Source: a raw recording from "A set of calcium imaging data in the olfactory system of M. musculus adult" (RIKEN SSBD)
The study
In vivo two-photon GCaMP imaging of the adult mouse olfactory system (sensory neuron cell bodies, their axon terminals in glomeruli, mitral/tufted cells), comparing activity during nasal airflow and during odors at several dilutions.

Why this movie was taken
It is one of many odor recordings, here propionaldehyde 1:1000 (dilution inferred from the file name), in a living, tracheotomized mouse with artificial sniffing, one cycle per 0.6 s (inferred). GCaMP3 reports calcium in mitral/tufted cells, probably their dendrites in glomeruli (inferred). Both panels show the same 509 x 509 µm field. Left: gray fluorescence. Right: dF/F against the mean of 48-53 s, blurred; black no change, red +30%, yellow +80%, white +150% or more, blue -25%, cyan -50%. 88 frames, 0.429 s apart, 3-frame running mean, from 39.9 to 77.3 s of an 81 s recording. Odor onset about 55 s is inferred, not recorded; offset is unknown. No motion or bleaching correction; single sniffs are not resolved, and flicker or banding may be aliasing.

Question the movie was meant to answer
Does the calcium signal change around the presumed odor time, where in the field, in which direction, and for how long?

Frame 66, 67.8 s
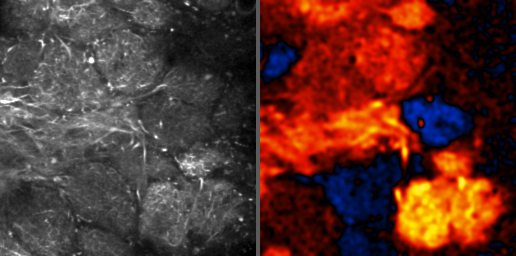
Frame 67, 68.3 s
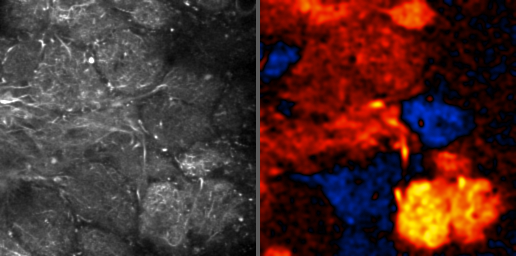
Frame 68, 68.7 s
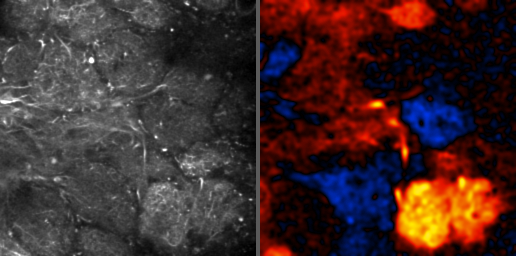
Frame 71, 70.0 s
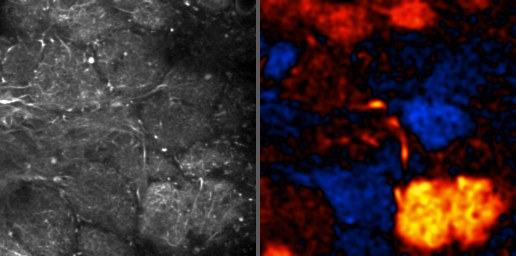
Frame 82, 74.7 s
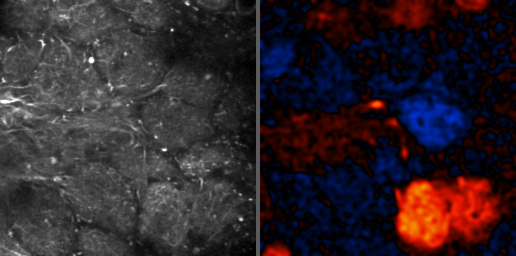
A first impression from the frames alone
A corner patch of mitral/tufted neuropil appears to switch on as most of the bulb switches off (possible OFF response). Seen: the corner is dim or barely raised through the plateau and at 67.8 s. It becomes clearly raised at 68.7-69.6 s, while the fibrous, large upper and small bright glomeruli collapse. It stays raised until about 75 s and is gone by 76.9 s. The notes do not mention it. Established: mitral/tufted cells can rebound after inhibition ends, and some bulbar cells respond at odor offset. Inference: these tufts may be released from inhibition when their neighbours lose drive, or a slow input may reach them late. Only a fragment is in view and there is no motion correction, so a labelled structure sliding in at the edge is a real alternative. A gradual fade over about 7 s without visible displacement of neurites makes that less likely.

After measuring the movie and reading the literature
Slow-rising corner patch may rise at odor end
In 3 of 3 recordings of a mouse smelling propionaldehyde, a corner patch of the olfactory bulb brightened slowly during the presumed odor and rose a little more as most neighbours switched off, though a separate "odor-off" reaction is not proven for this patch.

The tests that would decide this come first: varying odor duration, recording the valve, and blocking inhibition. None can be run on these files. The test that could be run for a separate offset event, excess over the earlier trend, failed for the corner both in the average (0.085 against a null of 0.097) and in at least two of three single trials.

What is seen is narrower than the first reader wrote. The corner patch does not switch on as the bulb switches off. In 3 of 3 trials it is already raised by 0.25 to 0.32 just before offset and then reaches 0.43 to 0.44. It looked dim beside much brighter regions. It fades slowly and is still about 0.19 above baseline at 76.8 s on average.

There is still a hint of an offset effect. In 3 of 3 trials the slope is nearly flat at 63.5-67.5 s and about 0.08 per second at 67.3-69.3 s, as the fibrous region falls to half by 68.2 s. The averaged step, 0.154, exceeds any step of the averaged trace in the baseline (0.088) or on the ramp (0.115), but the slope change is only 1.8 baseline SD. Choosing rising regions in one trial recovers the corner in 3 of 3 selections, with 6 of 6 positive held-out tests.

Lateral drift, clipping and a row-wide offset do not explain it. The 3-frame running mean can blur the timing but not create the rise. Axial movement remains open: landmark sharpness changed at some spots, without a consistent pattern near the corner.

The same tests do find clear offset rises elsewhere. A top-right patch goes from about 9% below baseline to 13-25% above, and a right-edge patch from slightly negative to about +0.1, in 3 of 3 trials each, far beyond noise. The lower-right pair is mixed: it steps up in two trials and not in the main one.

My reading is slow excitation plus a modest offset-linked rise, probability about 0.6. Release from inhibition is an untested cause, about 0.35, and slow excitation of fixed latency is a serious rival because all trials turn off at the same time.

The nearest paper opened reports slow-rising responses and occasional mitral off-responses to long odors; duration-tested OFF cells are known among juxtaglomerular neurons. What remains new is only reproducible offset rises in three edge patches of one field, for one odor. The source paper could not be read and may already show them.

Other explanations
1. Slow or late excitation peaking near 69.5 s, with no offset component. For: ramp from 59 s, single-trial ramp steps up to 0.166, failed trend test. Against: nearly flat at 63.5-67.5 s in 3 of 3. All three trials turn off at the same time, so fixed latency and offset locking cannot be separated. About 0.3.
2. Offset-driven afferent input, such as airflow or pressure change at valve switching, or a receptor-level OFF response. Artificial sniffing makes this plausible; no direct evidence or test. About 0.2.
3. Axial movement, blood volume or changed neuropil background. Lateral shift is excluded above 0.1 px, but depth is not measured. Landmark sharpness was not uniformly constant: a spot near the corner changed 0.1305 to 0.1248 in main (baseline SD 0.0029) but little in the other two; the upper spot rose in 3 of 3 and the middle spot in 2 of 3. The upper and middle spots are saturated and lie in tissue whose brightness changes, so this neither proves nor excludes axial shift. About 0.12.
4. Display, row-clamp or detector-offset artefact: rest of row does not step alike, no clipping. About 0.03.
These overlap with the main reading (rival 2 is one possible cause of it) and do not sum to 1.

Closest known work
Nearest: PMC4219419 (opened passages): two-photon imaging of mouse mitral, tufted and glomerular interneurons with long odors; slow-rising and persistent responses, and mitral cells 'occasionally showed off-responses' (citing Davison and Katz 2007, Kato 2012). Same: kinds of response in bulb output cells. Differs: cells, not a neuropil patch. Left as new: reproducible offset rises in neuropil patches at fixed places, best shown at the top-right and right edges.
PMC3578271 (opened passages): juxtaglomerular OFF neurons; offset locking shown by varying stimulus duration, the test missing here. Differs: interneurons.
PMC8059884 (opened passages): glutamate onto M/T dendrites in glomeruli shows slow 'facilitating' rises and prolonged increases. Differs: no offset step in passages read.
PMC3610170 (opened passages): M/T GCaMP2 glomeruli; sniff bursts can mimic offset responses in awake mice. Differs: sniffing here is artificial (inferred).
PMC8127944 (opened passages): M/T glomerular GCaMP6f; analysis window extended 1 s after the plume because of tufted rebound. Differs: no map of offset rises in passages read.
PMC11908152, PMC7073388 (opened passages): nothing comparable in passages read.

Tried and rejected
Switch-on from a dim state: rejected in 3 of 3. Lateral slide: rejected. Row or global offset, clipping: rejected. Separate offset event by trend excess: not established for the corner, per trial or averaged. Lower-right pair as support: mixed; jump positive in trials 7 and 8 but negative in main (-0.026, -0.044), although its decline slows in 3 of 3. Small bottom region in the same rows also rose slightly, 0.005, 0.039, 0.072. Axial-shift proxy: inconclusive. The 3-frame running mean smears a step over about 1.3 s but cannot create a rise of 0.1; raw frames, and the first and last parts of the recording, are not available.

